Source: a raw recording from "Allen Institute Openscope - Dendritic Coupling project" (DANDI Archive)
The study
The collection was made to test predictive-coding ideas by asking whether coupling between apical dendrites and cell bodies of pyramidal neurons depends on how well visual input matches predictions. Mice were habituated to Gabor sequences and natural movies, whose patterns were violated in later sessions.

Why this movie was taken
It is one of many recordings and was not chosen for what it shows. An awake, head-fixed female mouse (698808, Rbp4-Cre;Camk2a-tTA;Ai93, 112 days old), free to run on a wheel, is imaged in the anteromedial visual area. Layer 5 pyramidal neurons express GCaMP6f, which brightens when calcium rises. Two-photon planes recorded simultaneously: left, nominal depth 2 µm, aimed at apical dendrites; right, 320 µm, aimed at cell bodies. Bright cells can ghost at the same spot in the other panel. Movies, separated by 1 s blanks: 'Touch of Evil' forward 0.8-9.8 s; 'flower' reversed 10.8-19.8 s; 'flower' reversed then forward 20.8-29.8 s; 'Touch of Evil' reversed then forward 30.8-39.8 s; 'worms' forward then reversed 40.8-49.8 s. Logged mean running speed is 0 throughout. Motion-corrected and denoised; 3 raw frames averaged, about 0.32 s per frame; fixed contrast set separately per panel; scale not recorded.

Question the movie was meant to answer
Does calcium activity change in either plane, where and when, and is any change related between planes or to the visual movies?

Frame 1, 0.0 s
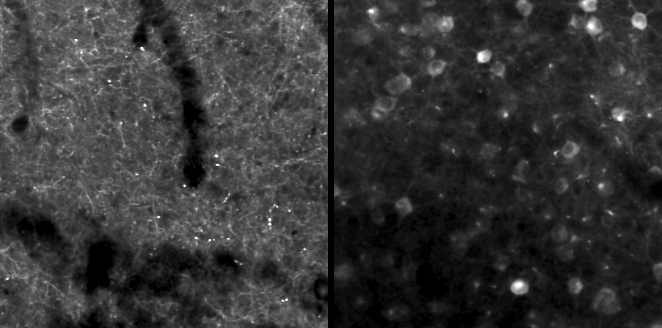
Layer 5 pyramidal neurons are being sampled at two ends. Their cell bodies and basal dendrites lie deep, and each normally sends an apical dendrite up to a tuft near the cortical surface. In other work, basal dendrites receive much of the local and feedforward input, while the tuft receives feedback from higher areas that may carry predictions. Spikes can travel back up into the tuft, and dendritic calcium spikes can drive bursts at the soma, so coupling between the two could depend on how well input fits expectation. The film clips, played forward or reversed, offer varied visual drive to this anteromedial area.

The first clip has not started and the mouse is still, so this is a baseline glimpse. The superficial plane is a dense mesh of fine GCaMP-filled processes with bright puncta, interrupted by unlabelled blood vessels. In the deep plane, many somata are dim rings because GCaMP6f is largely excluded from their nuclei. A few are bright throughout, such as the one low in the close-up; they may be active, or simply express more sensor or have it in the nucleus. One frame cannot decide, and no tuft branch can be traced to its soma.

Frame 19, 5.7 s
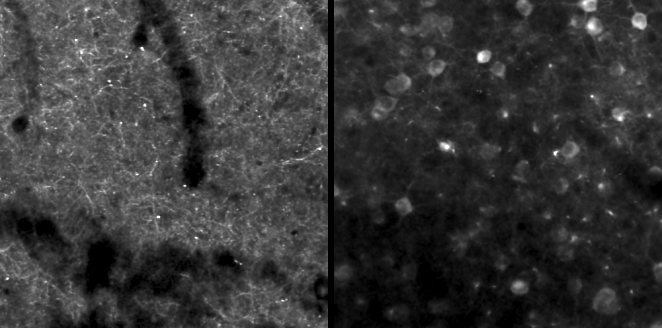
Single neurons and dendritic branches become active at different moments, with no population-wide response to the start of "Touch of Evil". The low bright soma loses half its added signal in about a second and then levels off, while its dimmer neighbour drops mostly by 0.9 s. This looks like calcium being cleared after spiking before the clip, so part of that soma's brightness was activity. The steadily bright soma higher up more likely has high sensor expression or nuclear filling. A column of superficial puncta fades over the same two seconds.

The strongest event comes at 1.9–2.2 s: a forked superficial process, a short segment at the lateral edge and a compact deep structure rise together. The fork is mostly dark by 2.5 s, while the deep structure settles only by about 3.5 s, as a thicker compartment would. They lie almost one above the other, as a vertical apical dendrite would place them, and the fork is too finely branched to be a ghost of the rounded structure.

A longer process at the lateral edge rises at 1.9, 2.8–3.2 and 5.7 s, each time with a compact spot beside a ring-shaped deep soma, perhaps an apical trunk in cross-section. A second branched superficial process joins them at 2.8 s. Their different positions argue against ghosting, but few coincidences do not establish one neuron. Another compact deep structure flares at 5.7 s, with no obvious superficial partner.

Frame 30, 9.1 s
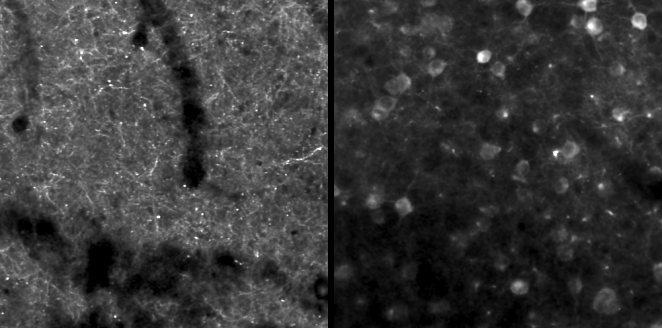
The lateral superficial branch and the compact spot beside the ring-shaped soma keep rising and falling together. Both climb from 5.7 s to a peak at 7.2 s, weaken by 7.9 s and recover at 8.5 s, probably repeated calcium entry during spiking or dendritic events. This strengthens the earlier match and makes shared activity more likely than chance. The ring-shaped soma itself changes very little, so the spot is probably a dendrite of another cell passing beside it.

Two further superficial pieces follow the same course: the branched process that lit at 2.8 s, strongest at 8.5 s and weaker by 9.1 s, and a short segment by the end of a vessel. Within this interval each tracks the spot closely (r about 0.9). Such tight co-variation fits branches of one tuft that dip in and out of the plane, although separate neurons sharing input remain possible; no connection is visible.

Other deep activity is independent: the compact flare of 5.7 s is largely gone by 6.9 s, consistent with calcium clearance after a brief event. A soma at the plane's edge brightens at 7.6 s, and one beside the polygonal soma at 9.1 s. "Touch of Evil" runs throughout, but a single showing cannot tie these events to its content.

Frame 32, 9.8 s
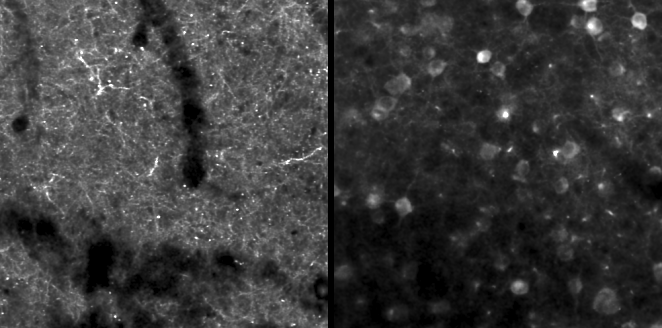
Two sets of superficial dendrites have an abrupt calcium event together. By 9.8 s several connected limbs of a tuft light across their branch points, where little had been distinct at 9.1 s. Calcium entry this widespread within about a third of a second fits a dendritic calcium spike or back-propagating spikes better than input to a single synapse, though the frame rate cannot show where it began.

In the same frame the adjoining branched process, the segment by the vessel's end and the spot beside the ring-shaped soma all jump as well, and the lateral branch rises a little. These four have tracked one another since 5.7 s, so the vessel-end segment belongs with that group rather than with the new limbs; shared input may have driven both cells at once.

In the deep plane a compact bright-centred structure and a small elongated one flare at 9.8 s. They do not match the tuft's position, so ghosting is unlikely; they are candidate partners, on one coincidence. The soma beside the polygonal one has climbed since 9.1 s alongside a short forked superficial process, another possible pair. "Touch of Evil" is just ending, so none of this can be assigned to its last images or its offset.

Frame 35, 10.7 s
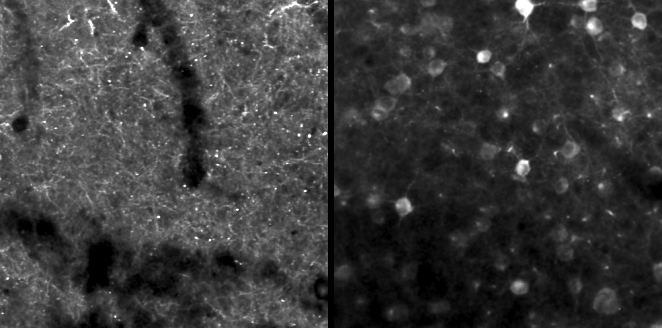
Activity passes from one set of cells to another during the blank, the busiest second so far, so these new events cannot be responses to "flower", which has not started; they may be spontaneous or follow the clip's offset. The tuft is still bright at 10.1 s but mostly faded by 10.4 s. The compact bright-centred deep structure peaks at 10.1 s and dims alongside it, keeping that pairing possible. The lateral branch and its deep spot also weaken together, as do the soma beside the polygonal one and its short superficial process.

The small elongated structure recovers at 10.4 s as a soma just below it brightens, and a faint process seems to join them. It may be that soma's dendrite, although its first flare at 9.8 s came while the soma stayed dim. The soma brightens further by 10.7 s, consistent with continued spiking.

At 10.7 s a soma at the plane's edge abruptly fills with signal, along with its proximal dendrites, probably from a burst. Several superficial branches light in that same frame, away from the soma's position, so they are not its ghost; a hazy patch over the vessel at exactly the soma's position probably is. The branches could be its tuft, though other cells may contribute.

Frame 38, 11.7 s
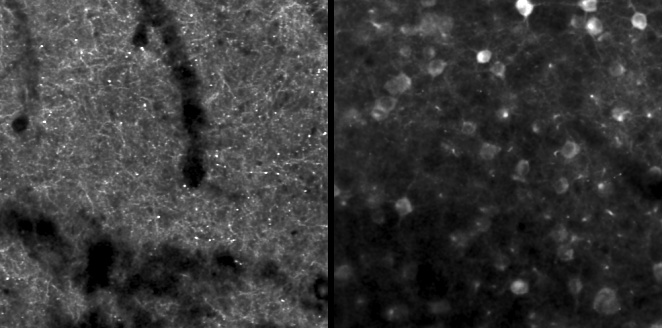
The neurons that burst during the blank are now recovering, and the start of "flower" at 10.8 s brings no population-wide response. The soma below the elongated process loses most of its added signal by 11.0 s and is a dim ring by 11.3 s. Its process fades in step, as a dendrite of that cell would, although the process had also flared at 9.8 s while the soma stayed dim. Such a rapid fall suggests spiking stopped and calcium was pumped out or buffered, with GCaMP6f following.

The edge soma stays very bright at 11.0 s, then declines through 11.7 s. The superficial branches that lit with it are already weaker at 11.0 s and mostly gone by 11.3 s. Thin dendrites generally clear calcium faster than somata (PMC6974354), so this lag still fits one neuron, but it rests on one event.

A previously faint soma near the middle of the deep plane becomes a distinct ring at 11.7 s, and a small structure near that plane's edge brightens too. Both follow clip onset by nearly a second, but one showing cannot establish visual responses.

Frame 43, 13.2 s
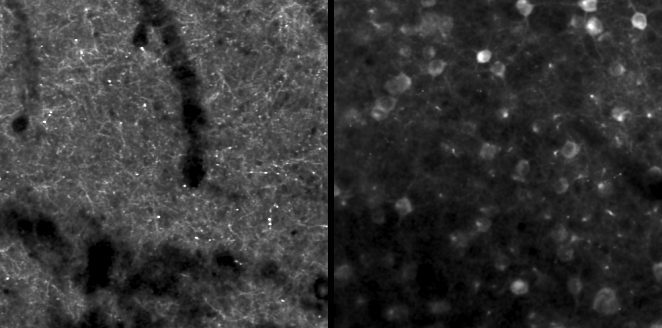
Two deep neurons spike almost together about 1.5 s into "flower", then recover rapidly. At 12.3 s a mid-plane polygonal soma and a lower, previously dim soma brighten sharply; a blurred soma lower in the field also flares. All are weaker by 12.6 s and near baseline by 12.9–13.2 s, as expected after brief bursts. The lower soma is brightest at a spot on its margin, perhaps a dendrite base or another process crossing it. Shared input could explain the synchrony, but one coincidence does not show a visual response.

One frame earlier, at 12.0 s, the small structure that rose at 11.7 s peaks together with a cell near it, and both then fade; the faint ring also subsides. Firing is therefore staggered over about half a second rather than locked to one moment.

Superficial branches and puncta also light at 12.3 s, some as candidate tuft partners. However, the short column of puncta that faded early in the movie rises again from 12.0 s, peaks near 12.9 s and remains bright at 13.2 s, outlasting the somata, so it probably belongs to another cell, as dendrite or axonal boutons. The edge soma is still recovering.

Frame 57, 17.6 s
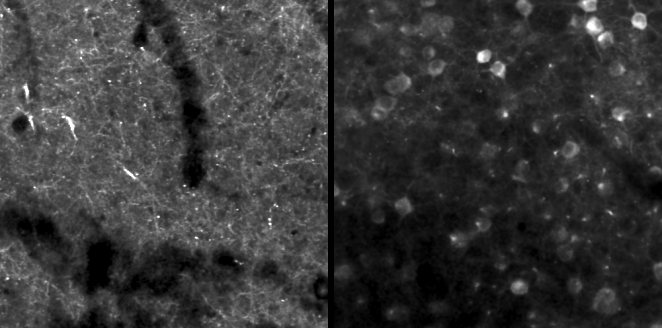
Layer 5 neurons keep firing in turn during reversed "flower", with two strong superficial events. At 16.4–16.7 s the spot beside the ring-shaped soma, the lateral branch, the branched process and the vessel-end segment all light together, as they did more weakly at 13.9 s; one neuron's trunk and tuft is now the best reading. In the same frames the soma beside the polygonal one and its short superficial process light again, a second pairing that repeats.

From 17.3 s, most strongly at 17.6 s, several thick, separate superficial segments light together while the vessels stay in place, so tissue movement is unlikely. They are probably branches of one tuft, lit by a dendritic calcium spike or back-propagating spikes. Two deep somata, one beside each of two bright cells, peak at 17.3 s; one had begun by 16.4 s. Either could be the partner, as could a lower soma active since 15.8 s. One of those bright cells itself brightens at 17.0 s, so its high signal is partly activity.

The elongated process fires at 14.8–15.1 s while the soma below it stays dark, so it is probably not that cell's dendrite. Other somata flare briefly at 14.8, 15.4 and 16.1 s, with no common response to the clip. The column of puncta fades by about 14 s and returns to a peak near 17.3 s.

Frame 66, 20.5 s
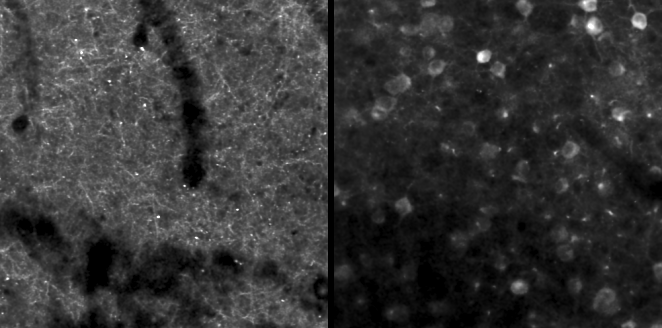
The strongly active neurons recover, and activity then moves to other cells before the field quiets in the blank. The tuft's thick segments are almost back to the background mesh by 18.3 s, so this was a brief calcium event rather than a sustained plateau. The two somata beside the bright cells are still raised at 18.3 s but subside by about 18.9 s. Slower somatic clearance, expected from a larger volume, keeps both as candidate partners without choosing between them.

Several deep cells and processes flare in a single frame at 18.0 s, with little new activity near the surface. The clearest is the lower soma that fired at 12.3 s, again brightest at a marginal spot; it decays by 19.5 s. Spikes that stay few or slow often fail to reach the tuft (PMC6974354), and their tufts may also lie out of plane. Superficial processes beyond the large vessel light at 18.6 s, and further segments and puncta join at 18.9 s, followed by rapid loss. This staggered order suggests separate cells or branches. A compact deep spot at the plane's edge also peaks near 18.9 s, a single coincidence.

The column of puncta fades by 19.5 s. After the clip ends at 19.8 s, only small deep structures flare, near 20.2 s, so no population-wide offset response appears.

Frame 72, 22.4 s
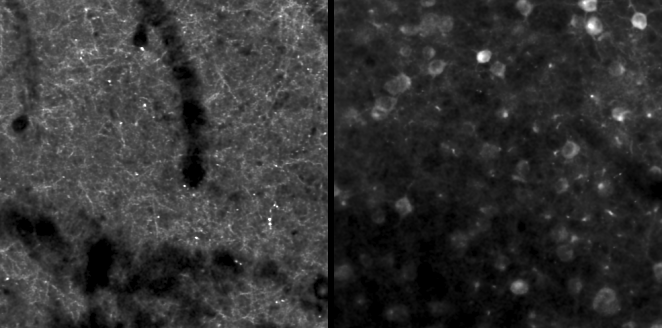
Activity is sparse as the second "flower" showing starts at 20.8 s: a few neurons spike briefly, with no population-wide onset response. A short superficial process beyond the large vessel lights at 20.8 s, is still strong at 21.1 s and is gone by 21.4 s. A compact deep structure at the plane's far edge has been rising since 20.5 s, in the blank, and peaks at 20.8 s, a candidate partner on one coincidence. It started before the clip, so it is not a response to it.

At 21.1 s the faint mid-plane soma that rose at 11.7 s becomes a clear ring, and a bright spot flares beside a pair of lower ring-shaped somata, not the lower soma of 18.0 s. Both subside by 21.4 s, fitting a few spikes each.

The column of puncta starts again at 21.4 s, strengthens by 21.7 s and stays bright at 22.4 s. It also followed the first "flower" onset by about a second, and both showings begin in reverse. But it was already bright before the first clip, did not rise after the first "Touch of Evil" onset and returned mid-clip at 17.0 s, so onset is not its only trigger. No soma holds its signal alongside it, so its source is probably outside the deep plane.

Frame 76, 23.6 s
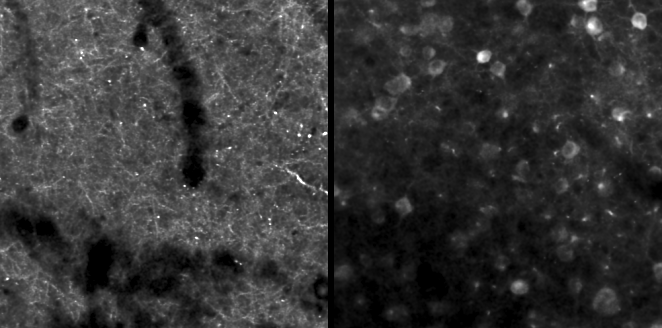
A superficial dendrite takes up calcium in a strong, abrupt event by 23.6 s, while the deep cell bodies stay almost silent. A branch near the lateral edge, barely clearer at 23.3 s, lights along a continuous segment one frame later. The thin process that appears to fork from it is the lateral branch that follows the spot beside the ring-shaped soma, and it stays dark. This newly lit segment, in turn, did not light in any of that branch's earlier events. The two are therefore more likely dendrites of different cells that cross here than one dendrite with a spike confined to one limb; in primary visual cortex only about 3% of tuft transients were branch-specific (PMC6974354).

Nearby, a scatter of round puncta begins to brighten at 23.3 s and is much stronger at 23.6 s. They could be branches of the same tuft cut in cross-section, or boutons of an active axon. Puncta beside the vessel's end had already risen by 23.0 s, so they are probably a separate source.

The column of puncta fades steadily from 22.4 s as its calcium is cleared. No soma clearly rises with the branch; its parent may lie outside the deep plane or may not have burst. The event comes almost 3 s into "flower", with no evident link to onset.

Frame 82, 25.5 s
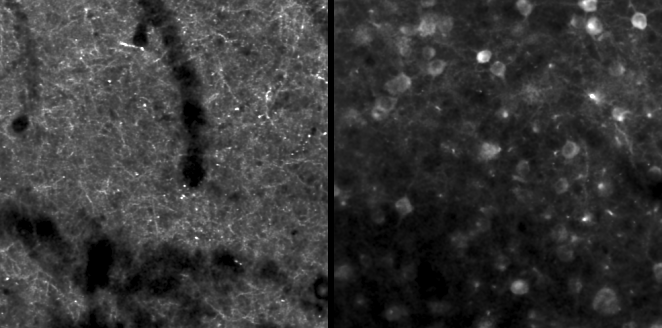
Several layer 5 neurons become active close together by 25.5 s, after about a second of quiet. The mid-plane polygonal soma that fired at 12.3 s begins to rise around 24.9 s and climbs over the next two frames, fitting repeated spikes rather than one brief burst. At 25.5 s the compact deep structure of 2.2 s flares again with a surrounding haze, nearby thin dendrites light, and blurred somata strengthen. A diffuse patch that began at 25.2 s also grows, probably an active cell or its dendrites just out of focus.

Near the surface, the forked process that accompanied that compact structure at 2.2 s lights with it once more. This repeat, with one lying almost directly above the other, makes a vertical apical dendrite a good explanation. A short process beside the vessel appears at 25.2 s and strengthens together with both the diffuse patch and the polygonal soma, a tentative pairing with either. The branch of 23.6 s had largely cleared by 24.3 s, so its calcium event was brief.

If "flower" switches direction halfway, the change falls near 25.3 s. It could have recruited the later cells, but not started the earlier soma's rise, and one showing cannot separate it from spontaneous firing.

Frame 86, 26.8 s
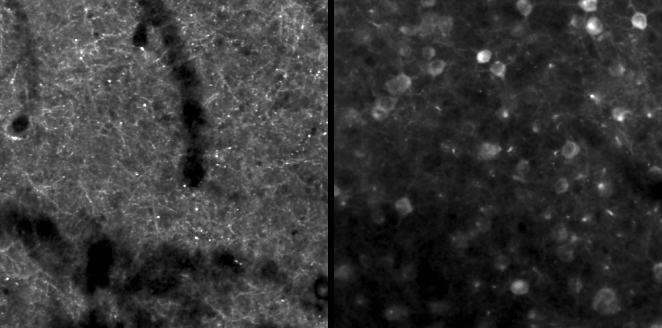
One deep structure and its superficial branches complete a second shared event. The compact deep structure peaks at 25.8 s with a stronger haze, just as the forked process is brightest and the short segment at the lateral edge joins it, the same three that lit at 2.2 s. The superficial branches are largely back in the mesh by 26.2 s, while the deep signal declines through 26.8 s, again the slower of the two. The repeat strengthens their pairing, although a shared network event could do the same.

The short process beside the vessel has mostly faded by 25.8 s, in step with the diffuse deep patch. The polygonal soma instead dips and fires again, peaking at 26.5 s, without that process, so the patch is the better partner.

At 26.2 s the soma touching a steadily bright cell, active earlier near 17.3 s, flares with its proximal dendrites, probably a short burst, and is near baseline by 26.8 s. No superficial branch clearly lights with it, so its tuft may lie out of plane or be weakly recruited. At 26.8 s, puncta along a vessel and a process by another vessel's end brighten, without a clear somatic partner.

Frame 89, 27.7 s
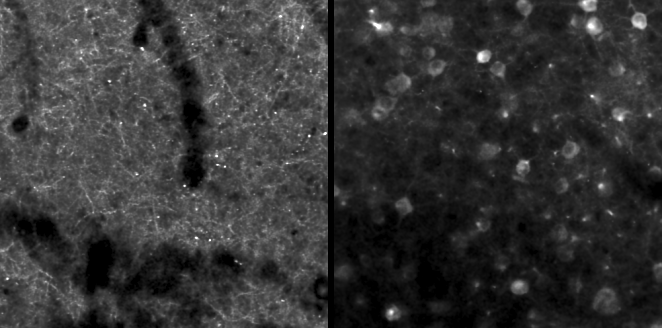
A superficial dendrite has a brief calcium event alongside firing in two deep cells. A branch beside the large vessel lights at 27.1 s and is strongest at 27.4 s, when segments across the vessel join it; all are nearly gone by 27.7 s. They could be one tuft crossing over the vessel, but no link is visible. A soma near the deep plane's lower edge and a compact cell with bright processes at its upper corner also rise at 27.1 s and peak at 27.4 s. Both are still raised at 27.7 s, fitting slower somatic clearance. Identical timing makes each a candidate partner, and shared input could drive both.

The mid-plane soma that burst at 10.7 s abruptly becomes a bright ring at 27.4 s and holds most of its signal at 27.7 s, so it probably fired another burst. The elongated process above it is already fading, which again argues against its being that cell's dendrite. The lower soma of 12.3 and 18.0 s flares more weakly. A compact spot beside another, dimmer ring also flares at 27.1 s; the spot paired with the lateral branch stays dark, and so does that branch. This all comes about two seconds after any halfway reversal of "flower", with no evident link.

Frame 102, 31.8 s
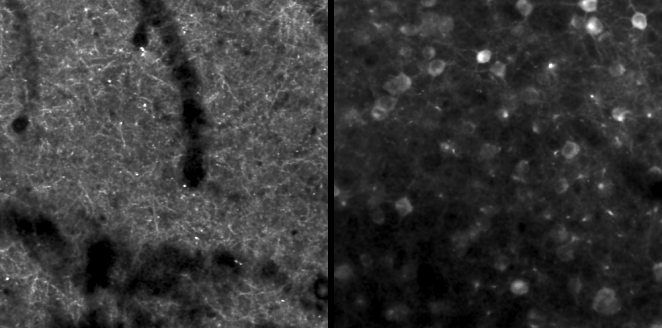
Layer 5 activity subsides to a quiet field, then a few single cells fire around the start of reversed "Touch of Evil" at 30.8 s. The mid-plane soma loses most of its added signal by 28.4 s, so its spiking was a brief burst. The compact upper-corner cell is also down by then, while the lower-edge soma, although much dimmer, takes until about 29.0 s to settle. Another soma at the deep plane's lower edge flares briefly at 29.0 s. The blank brings no clear offset response.

The strongest event here is at the deep plane's lower edge: a compact structure starts at 30.6 s, still in the blank, peaks at 30.9 s and is fading by 31.2 s. A superficial segment beside the large vessel rises and falls with it, a tentative pairing. Having begun early, it is not an onset response.

At 31.2 s the soma touching a steadily bright cell flares again with its proximal dendrites, as does a separate short process; both are largely down by 31.8 s. Then a compact deep spot brightens sharply, perhaps an apical trunk in cross-section, with a weaker rise in a small cluster of deep processes; puncta by a superficial vessel's end strengthen with it. The 31.2 s burst follows clip onset closely, but the same cell fired mid-clip at 26.2 s, so onset is not its only trigger.

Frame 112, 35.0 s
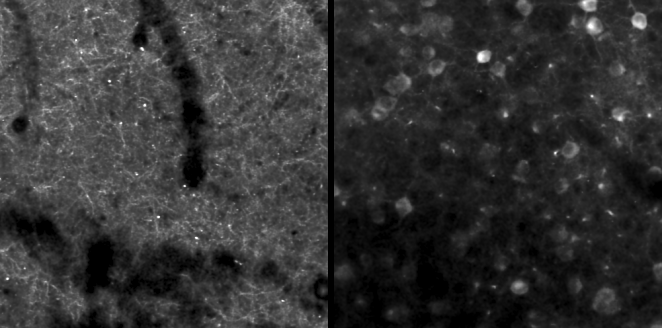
Single cells and dendrites light in turn during reversed "Touch of Evil", so activity remains sparse without population-wide recruitment. At 32.1 s a soma comes up where the diffuse patch was at 25.5 s, and the compact deep structure of 5.7 s flares with it; both are brief. The short superficial process that lit with the patch earlier stays dark, so that pairing weakens. The compact deep spot of 31.8 s is mostly faded by 32.5 s.

At 33.4–33.7 s the spot beside the ring-shaped soma, the lateral branch, the branched process and the thin curved segment by the vessel's end light together, after some 16 s in which all four were quiet. Falling silent and returning together, in both planes, is strong support for one neuron's trunk and tuft. The superficial parts are mostly gone by 34.0 s, the spot a little later. A punctum just beyond the curved segment had brightened already at 32.8 s, so it is probably a separate process.

A segment beyond the large vessel flares at 33.7–34.0 s and is largely gone by 34.4 s. A lower soma rises weakly with it and stays raised longer, a candidate partner on one coincidence; another compact deep spot flares at 34.4 s. Any halfway reversal, near 35.3 s, has not yet occurred and cannot have caused these events.

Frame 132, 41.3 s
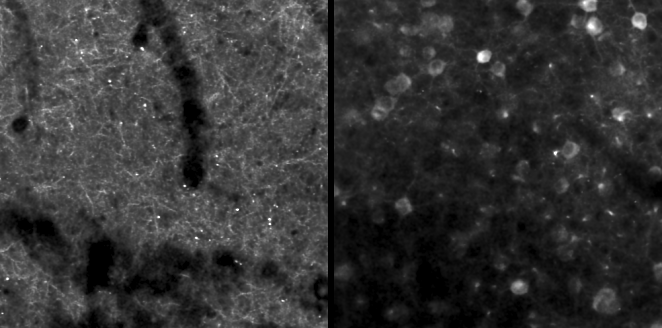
Layer 5 falls nearly silent in both planes for about five seconds. From about 34.7 to 39.7 s the active area drops below a tenth of its earlier average, with only a flicker in the elongated process and a few tiny deep puncta around 37.5–38.4 s. The tissue stays in focus and the mouse still, so this is probably a real lull, perhaps a change in cortical state. It begins before any halfway reversal near 35.3 s and "Touch of Evil" plays throughout, so the images neither start it nor break it.

Firing resumes just after the clip ends. The spot beside the ring-shaped soma rises from 40.0 s and peaks at 40.3 s, about as high as in its middling earlier events, while that soma barely changes. The lateral branch, the branched process and the vessel-end segment light with it, again as one neuron's trunk and tuft would. The low bright soma flares at 40.3 s too, and a soma near the plane's edge at 40.7–41.0 s, so shared network input or an offset response remains possible. The superficial branches fade first, while the spot stays raised, as a thicker process would clear calcium more slowly.

At 41.3 s the column of puncta returns, 0.5 s into "worms". It also rose soon after both "flower" onsets but not after either "Touch of Evil" onset, so an onset link is worth testing.

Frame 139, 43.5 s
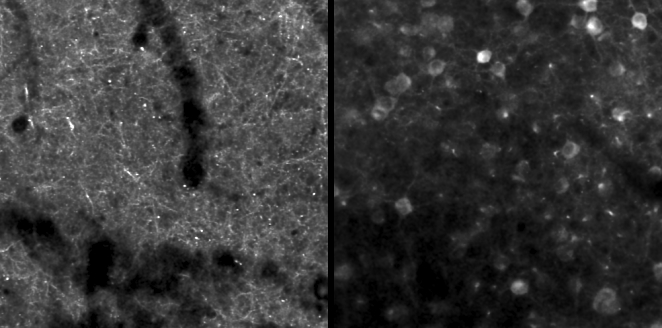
A superficial dendritic arbor takes up calcium abruptly at 43.5 s, while the deep plane stays quiet. Separate segments beside the lateral vessel, a thicker one nearby and a process farther along light together, little having changed at 43.2 s. This is the arbor that lit at 17.6 s: the same segments return as a set, about three-quarters of the active area coinciding. Such all-or-none repetition fits one tuft dipping through the plane, lit by a dendritic calcium spike or back-propagating spikes, better than several neurons. The two somata that peaked beside the bright cells at 17.3 s stay dark now, which argues against both as its parent. In primary visual cortex only 1.4% of tuft events lacked a somatic one (PMC6974354), so the parent more likely lies outside the deep plane than stays silent.

The spot beside the ring-shaped soma returns to near baseline by about 42.5 s, two seconds after its 40.3 s flare, a slow clearance that fits a large calcium load or a few added spikes near 41.3 s. The column of puncta is strong at 41.6–42.2 s and mostly gone by 43.2 s, again without a somatic partner.

The arbor's event comes 2.7 s into "worms", well before any halfway reversal, so neither onset nor reversal readily explains it.

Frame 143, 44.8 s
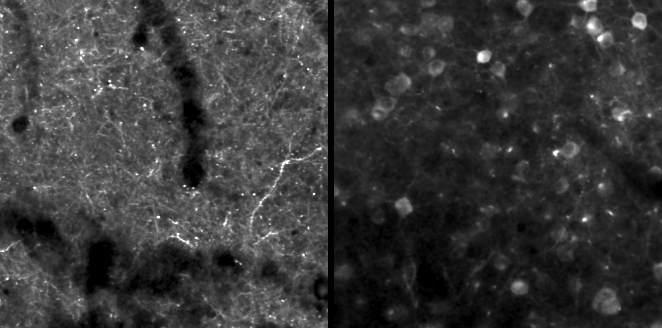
Activity passes from the first arbor to other layer 5 neurons, ending with a widespread superficial event at 44.8 s. The arbor peaks together at 43.8 s and mostly fades by 44.1 s, supporting one brief tuft event. A branch beyond the large vessel rises at 43.8 s, peaks at 44.1 s and dims by 44.8 s. A soma near the deep plane's edge peaks at 43.8 s and fades sooner, and it also fired at 40.7–41.0 s without that branch, so their pairing is weak.

At 44.8 s a long dendrite lights across what looks like a branch point. One limb is the familiar lateral branch, and the spot beside the ring-shaped soma, the branched process and the vessel-end segment light with it, as in that neuron's earlier events. The long stem below the junction stayed dark in all those events, so it is probably a second cell's dendrite crossing there, lit by back-propagating spikes or a dendritic calcium spike. Segments near the large vessel and limbs of the tuft seen at 9.8 s light too, so several cells are recruited.

In that frame a soma beside the other bright cell, last active at 17.3 s, flares, as do a compact deep spot, the elongated process and some thin dendrites. Shared input could explain this synchrony, leaving partners unresolved. Any halfway reversal of "worms", near 45.3 s, is still to come.

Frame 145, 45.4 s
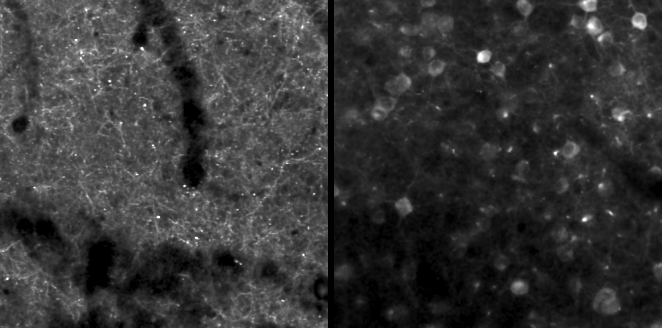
The widespread superficial event ends within about 0.6 s, but its parts do not end together, so more than one neuron contributed. The long stem keeps about three-quarters of its signal at 45.1 s and is a faint line by 45.4 s, as expected when calcium entry stops and a thin process clears its load. The lateral branch, the branched process and the vessel-end segment fall with the spot beside the ring-shaped soma, consistent with their being one neuron.

Limbs of the tuft that lit at 9.8 s instead strengthen at 45.1 s before they too fade by 45.4 s. The compact bright-centred structure that accompanied that tuft earlier stays dark, which argues against it as the partner. The elongated process lights again, as it did at 9.8 s, but it also fired without the tuft, so it too is an unproven match.

In the deep plane the compact spot near the lower rings nearly doubles to its peak at 45.1 s and remains partly raised at 45.4 s, so it matches the later superficial limbs better than the stem. The soma beside the other bright cell also peaks at 45.1 s and then drops by more than half in one frame, fitting a short burst. The decline was under way before any reversal near 45.3 s, so reversal cannot have started it.

